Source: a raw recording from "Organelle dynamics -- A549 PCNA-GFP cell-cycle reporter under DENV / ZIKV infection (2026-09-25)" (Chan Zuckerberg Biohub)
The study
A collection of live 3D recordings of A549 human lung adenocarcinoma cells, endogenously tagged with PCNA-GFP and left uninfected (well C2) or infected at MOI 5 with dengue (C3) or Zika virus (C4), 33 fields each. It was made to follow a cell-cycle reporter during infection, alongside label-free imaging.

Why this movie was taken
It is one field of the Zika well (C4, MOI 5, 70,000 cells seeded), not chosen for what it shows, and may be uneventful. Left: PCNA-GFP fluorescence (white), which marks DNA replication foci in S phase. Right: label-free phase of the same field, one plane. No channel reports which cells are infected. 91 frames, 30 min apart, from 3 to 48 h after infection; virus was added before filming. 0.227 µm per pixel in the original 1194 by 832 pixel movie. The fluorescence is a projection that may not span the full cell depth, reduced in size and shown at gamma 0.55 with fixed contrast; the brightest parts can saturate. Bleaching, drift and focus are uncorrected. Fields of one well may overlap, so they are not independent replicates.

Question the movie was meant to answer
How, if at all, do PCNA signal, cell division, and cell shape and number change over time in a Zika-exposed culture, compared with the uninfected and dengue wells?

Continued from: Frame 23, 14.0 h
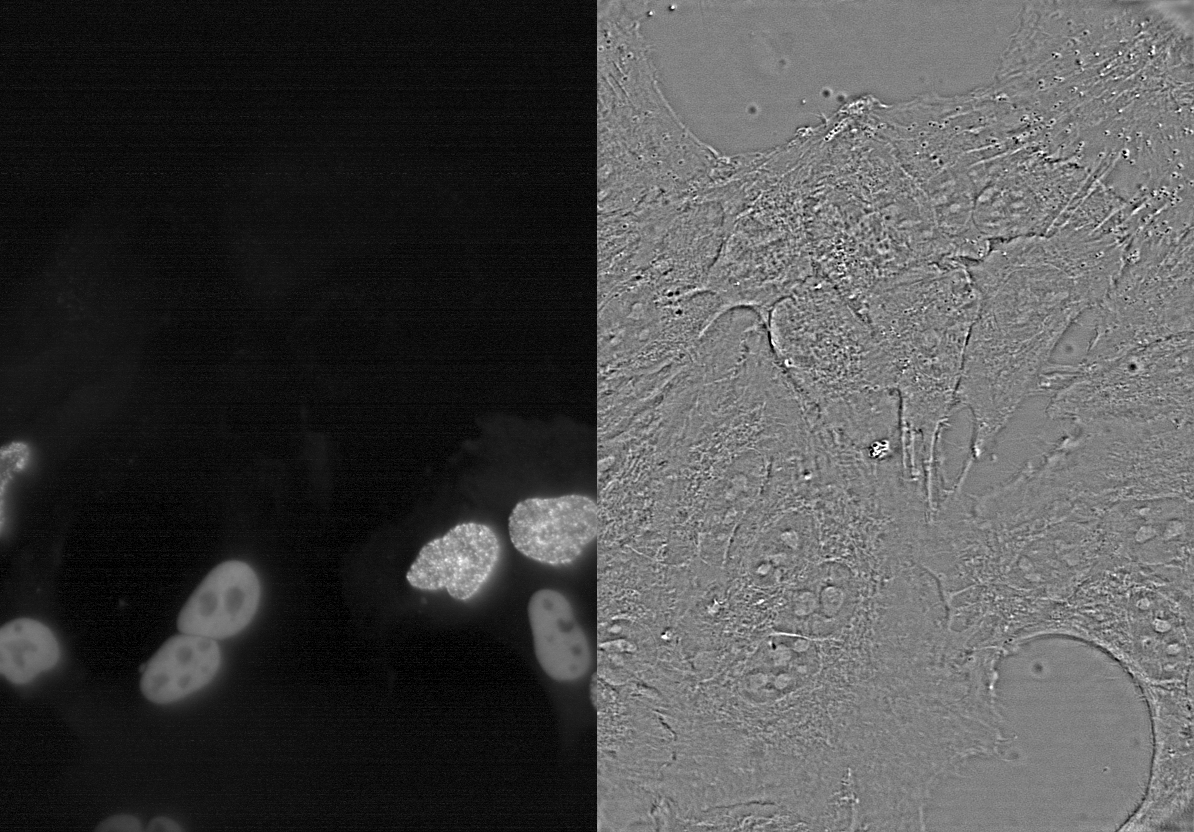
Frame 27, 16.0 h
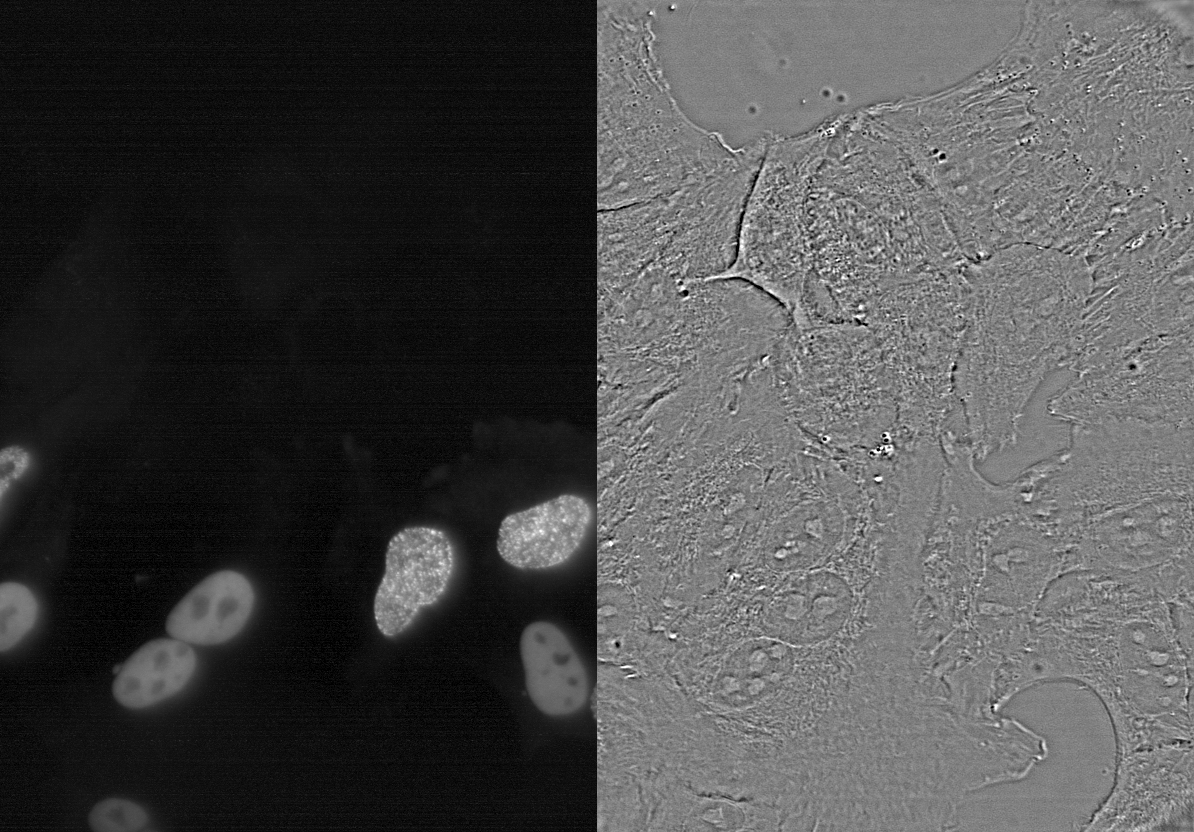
The two S-phase neighbours are still copying DNA about 9 h after onset. Both keep many PCNA foci through the interior and in a row along the rim, without the few large foci that marked late S in earlier cells. That fits mid S, with peripheral chromatin replicating. Nine hours does not yet show a viral delay, since S phase often lasts 8 to 10 h in cultured human cells.

The lobed nucleus turns and lengthens, pushing its narrow lobe out again from 15.5 h. So the drawing-in at 14.0 h was temporary, and cytoskeletal forces are probably reshaping one soft nucleus without stopping replication. The binucleate candidate stays focus-free after 13 h, as do the other smooth nuclei, and no cell rounds for mitosis.

The sheet is closing its lower gap: a ruffling edge advances over bare substrate from 15.0 h, probably by actin-driven protrusion. In the upper sheet, granular cells tighten into straight, three-cornered margins, suggesting contractile tension. Neither behaviour identifies infection.

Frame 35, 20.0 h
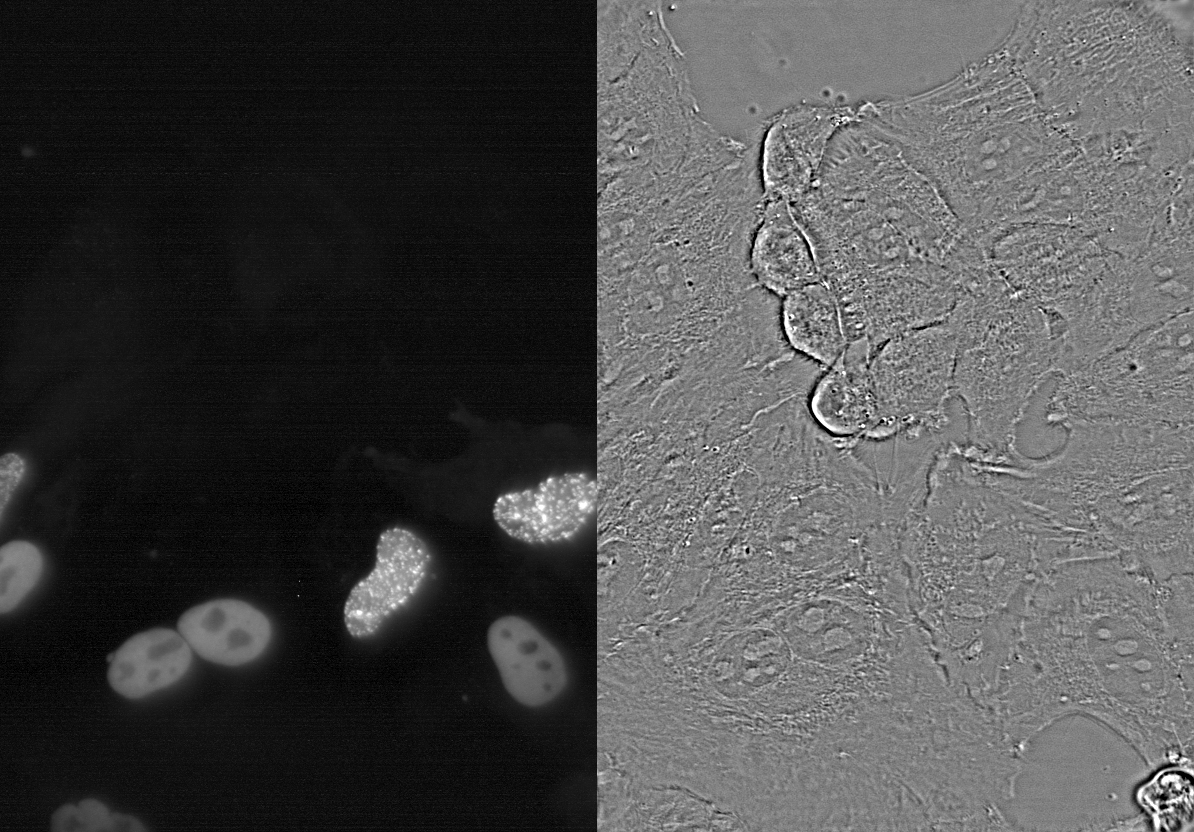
Three PCNA-poor cells in the upper sheet have probably divided within about 1.5 h. One granular cell is a single sphere at 17.0 h and two touching, blebbing spheres by 17.5 h; the three-cornered cell above it becomes a similar pair at 18.5 h; and a third cell, deeper in the sheet, is replaced by two round bodies at 19.0 h. The straight margins I put down to contractile tension were therefore probably, at least in part, withdrawal before mitotic rounding. The pairs respread at different rates: the third is nearly flat again by 20.0 h, while the first two remain compact in a row along the sheet's edge, so position may matter more than age.

The two S-phase neighbours are still replicating about 13 h after onset. Their foci become fewer, coarser and brighter, especially by 20.0 h, consistent with mid-to-late S. That is not yet a delay: four nuclei timed in uninfected wells of this experiment took about 14 to 15.5 h to replicate.

The binucleate candidate stays focus-free after 17 h. The lower gap has not closed, so its ruffling advance was temporary. A refractile, granular round cell persists beside it from 17.0 h, possibly dying.

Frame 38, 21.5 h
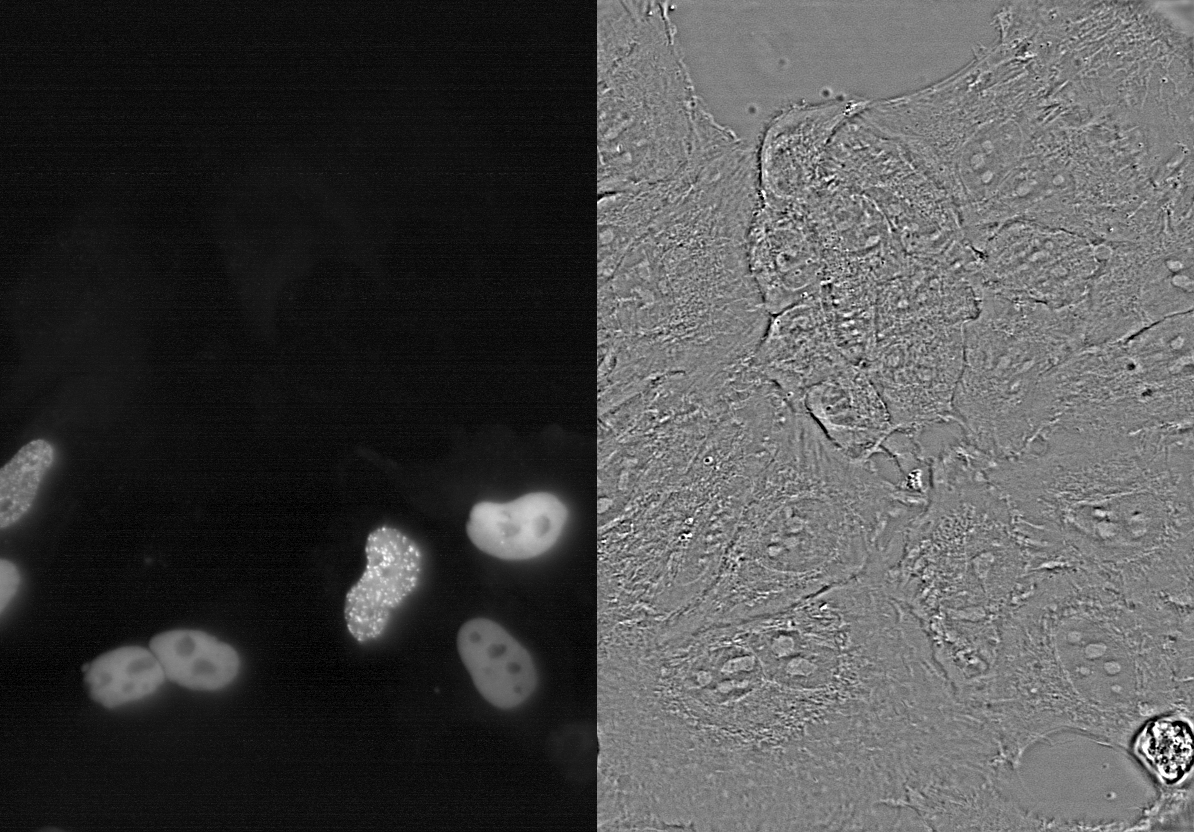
One of the two S-phase neighbours has finished copying its DNA, while the lobed nucleus is still replicating. In the finisher, crowded foci at 20.5 h resolve into fewer, larger spots at 21.0 h, as expected when only late-replicating, probably heterochromatic, domains remain. By 21.5 h its PCNA is bright and almost uniform outside the nucleoli, so nearly all clamps have unloaded and the cell is probably in G2. Its S phase lasted about 14 h, as in uninfected cells of this experiment (about 14 to 15.5 h in four nuclei), so nothing here points to a viral slowing. The lobed nucleus keeps many small foci after more than 14 h, so the near-synchrony of these possible sisters has broken down.

The four presumed daughters along the sheet's edge have mostly flattened, the lowest still partly raised although its pair separated first. Respreading therefore does not simply follow age; free space or neighbour contact may matter. The sheet also closes a small opening beside them.

The binucleate candidate stays focus-free. The refractile cell remains round and coarsely granular after 4.5 h, which favours dying over ordinary mitosis.

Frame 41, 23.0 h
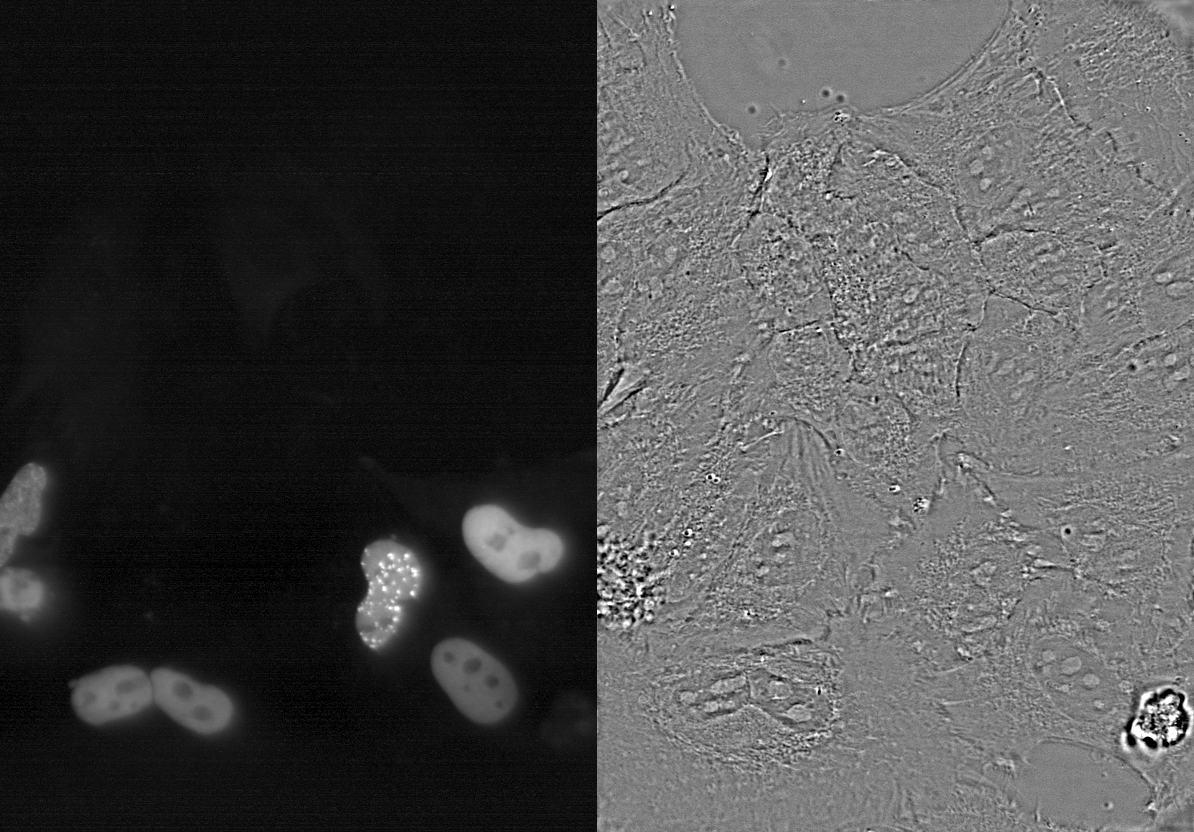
The lobed nucleus is now reaching late S phase. Its many small PCNA foci give way to fewer, larger ones, and by 23.0 h these stand out against smooth nucleoplasm, as expected when mainly late-replicating chromatin remains. Replication has lasted about 16 h, slightly longer than in the uninfected nuclei timed, but it is progressing rather than stalled. Its former S-phase neighbour stays smooth, supporting G2 for at least 1.5 h, while its nucleus becomes indented.

At the edge, below the nucleus that fired at 13.0 h, the G1 daughter of the 9.0 h division is probably dying. Its smooth nucleus slides along the edge until 22.5 h; at 23.0 h a cell packed with coarse, refractile granules or vacuoles lies there, its nucleus small with uneven PCNA. It never showed foci in 14 h, so it probably dies from G1. Zika can swell ER-derived vacuoles in other cells (PMC6971992), but this cell's infection is unproven, and the two could be different cells.

The presumed daughters have flattened into the sheet, and the small opening below them is closed by 22.5 h, so even the slow respreader recovered. The refractile cell has become more irregular, strengthening death. The binucleate candidate remains focus-free.

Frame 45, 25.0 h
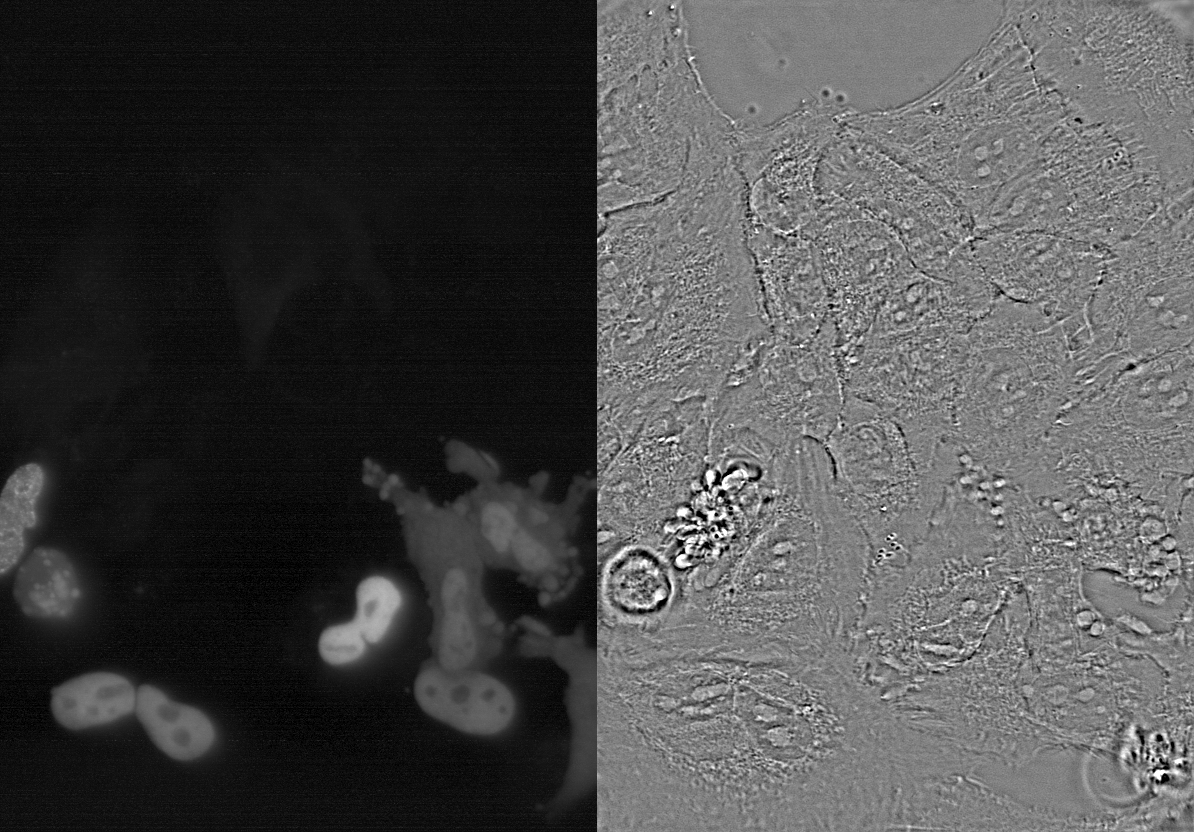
The neighbour that took 14 h to replicate has entered mitosis and probably divided. Its nucleus is intact at 24.0 h. By 24.5 h the cell is a sphere on retraction fibres, with PCNA-GFP spread throughout after envelope breakdown. At 25.0 h it is replaced by two blebbing, already spreading bodies, probably daughters, with PCNA re-entering their nuclei. Both nuclei look bilobed, so uneven envelope reassembly or missegregation is possible. G2 lasted about 2.5 to 3 h.

The lobed nucleus keeps only a few large foci at 23.5 h and is bright and smooth from 24.0 h, so it has probably entered G2 after about 17 h of replication, somewhat longer than the uninfected nuclei timed.

The granular edge cell, probably the earlier G1 daughter, is dying: it sheds PCNA-positive fragments from 23.5 h and is a round cell with patchy PCNA by 25.0 h, beside a coarsely blebbing mass with little PCNA whose origin is unclear. The older refractile cell gains a clear balloon, suggesting membrane failure. Infection could contribute, but remains unproven. Another cell reaches in from the opposite edge at 25.0 h with unusually strong cytoplasmic PCNA. The binucleate candidate stays focus-free.

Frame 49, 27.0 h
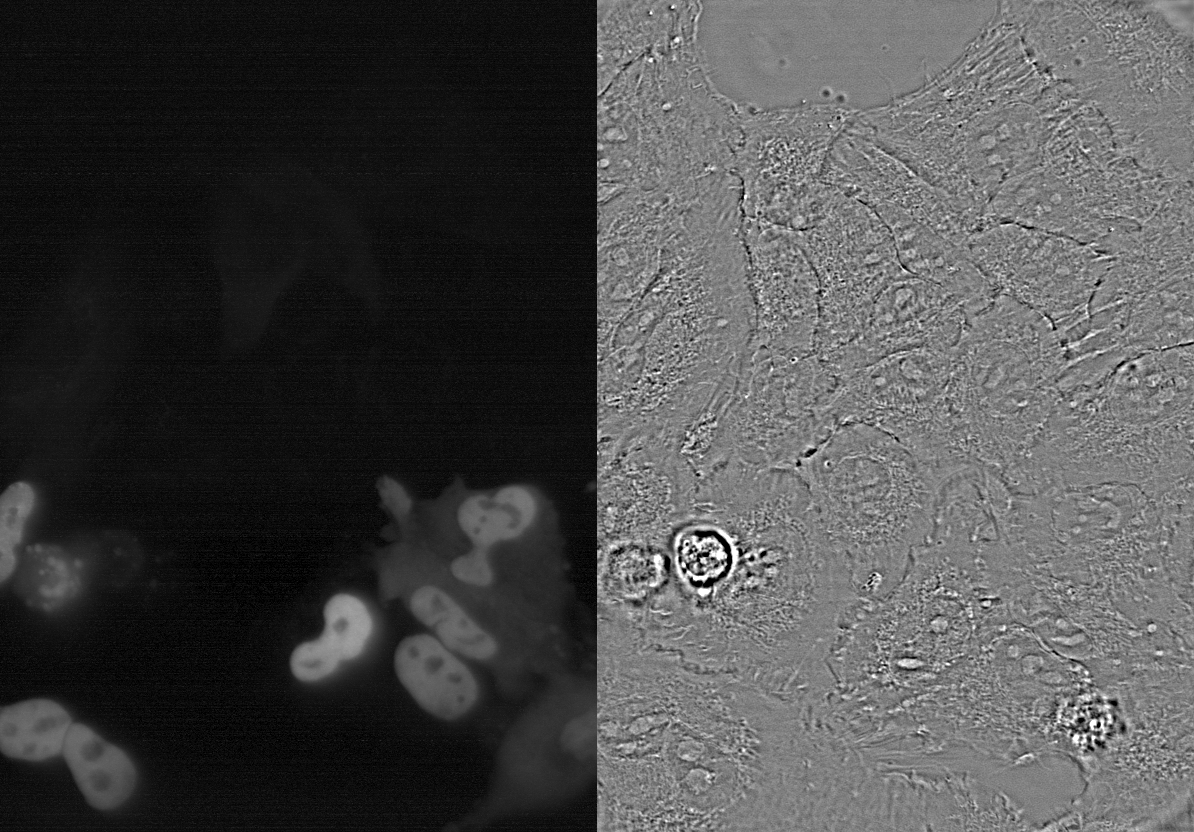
The 14 h cell's daughters have re-entered interphase, but one has an abnormal nucleus. By 26.0 h both have flattened, with PCNA excluded from re-formed nucleoli, although much GFP remains cytoplasmic. The lower daughter resolves into one elongated nucleus, while the upper one pinches into a curved large lobe and a small lobe by 26.5 h. This favours uneven envelope reassembly or missegregation for that daughter only. The cell that came in from the edge spreads beside them, its cytoplasm still rich in PCNA around a weakly marked nucleus, so import or retention may be poor, or it too may have left mitosis recently.

The edge nucleus loses its crowded foci and is nearly smooth by 27.0 h, so it is finishing S phase, about 14 h after onset if it is the nucleus that fired at 13.0 h. The lobed nucleus stays smooth, consistent with 3 h of G2; its neck broadens, supporting a single nucleus.

The blebbing mass contracts into a refractile sphere by 26.5 h, while the round cell with patchy PCNA loses its sharp rim at 27.0 h. Both are probably dying. The older refractile cell's balloon disappears by 25.5 h, perhaps through rupture. The binucleate candidate remains focus-free after 24 h.

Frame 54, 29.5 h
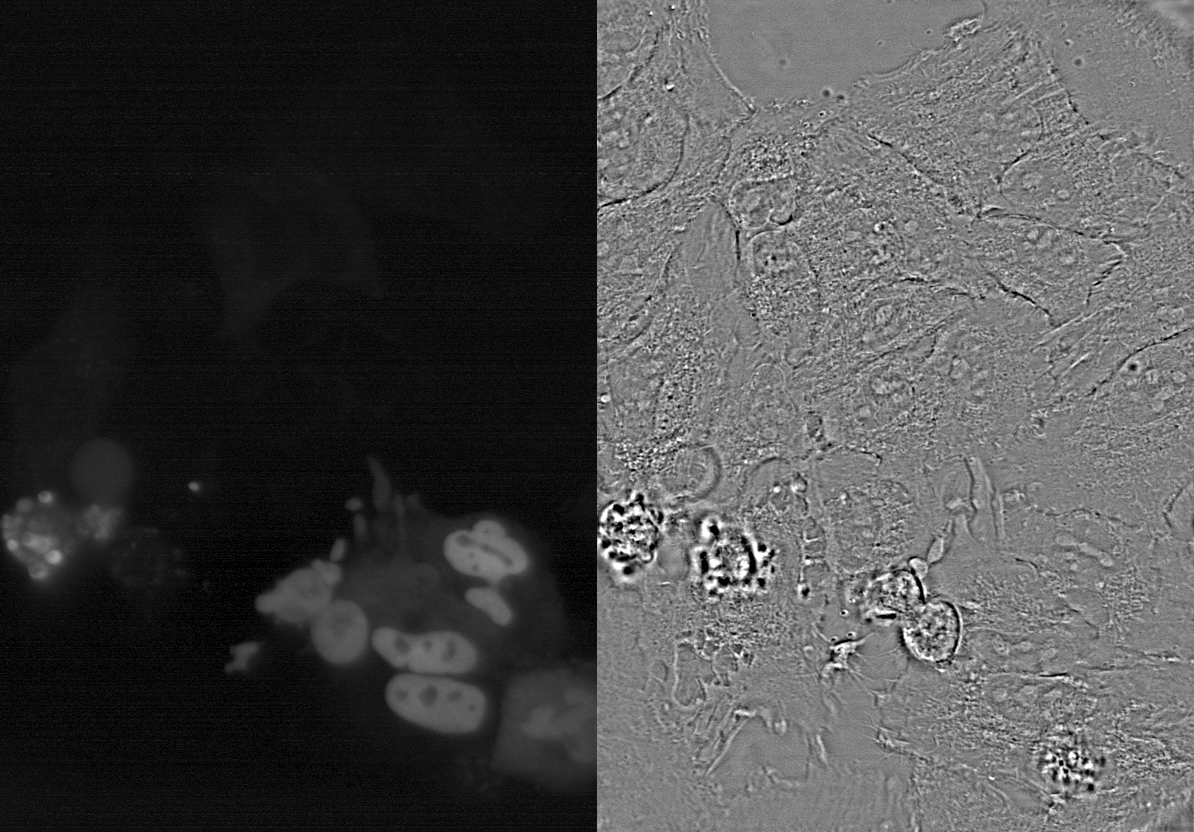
The lobed-nucleus cell has entered mitosis and probably divided, so its 17 h S phase was slow but did not block division. At 28.0 h, PCNA floods the still-spread cytoplasm while a nuclear remnant remains, which catches envelope breakdown. By 28.5 h the cell is pulled in between anchored corners, with a narrow dark bar where aligned chromosomes probably exclude PCNA; the bar is sharper at 29.0 h, and two touching, blebbing bodies, probably daughters, replace it by 29.5 h. G2 lasted about 4 h. A single plate fits one nucleus, though two could merge onto one.

The edge cell that had just finished S phase instead dies: its smooth nucleus gives way to a blebbing cell by 28.0 h, then bright rounded PCNA fragments, suggesting apoptosis. Beside it, a pale balloon swells from 27.5 h, probably a membrane bleb from the patchy dying cell. Clustered deaths could reflect infection, but no infection marker tests this.

The touching smooth pair, probably the binucleate candidate, leaves the field by 28.5 h, its fate unresolved.

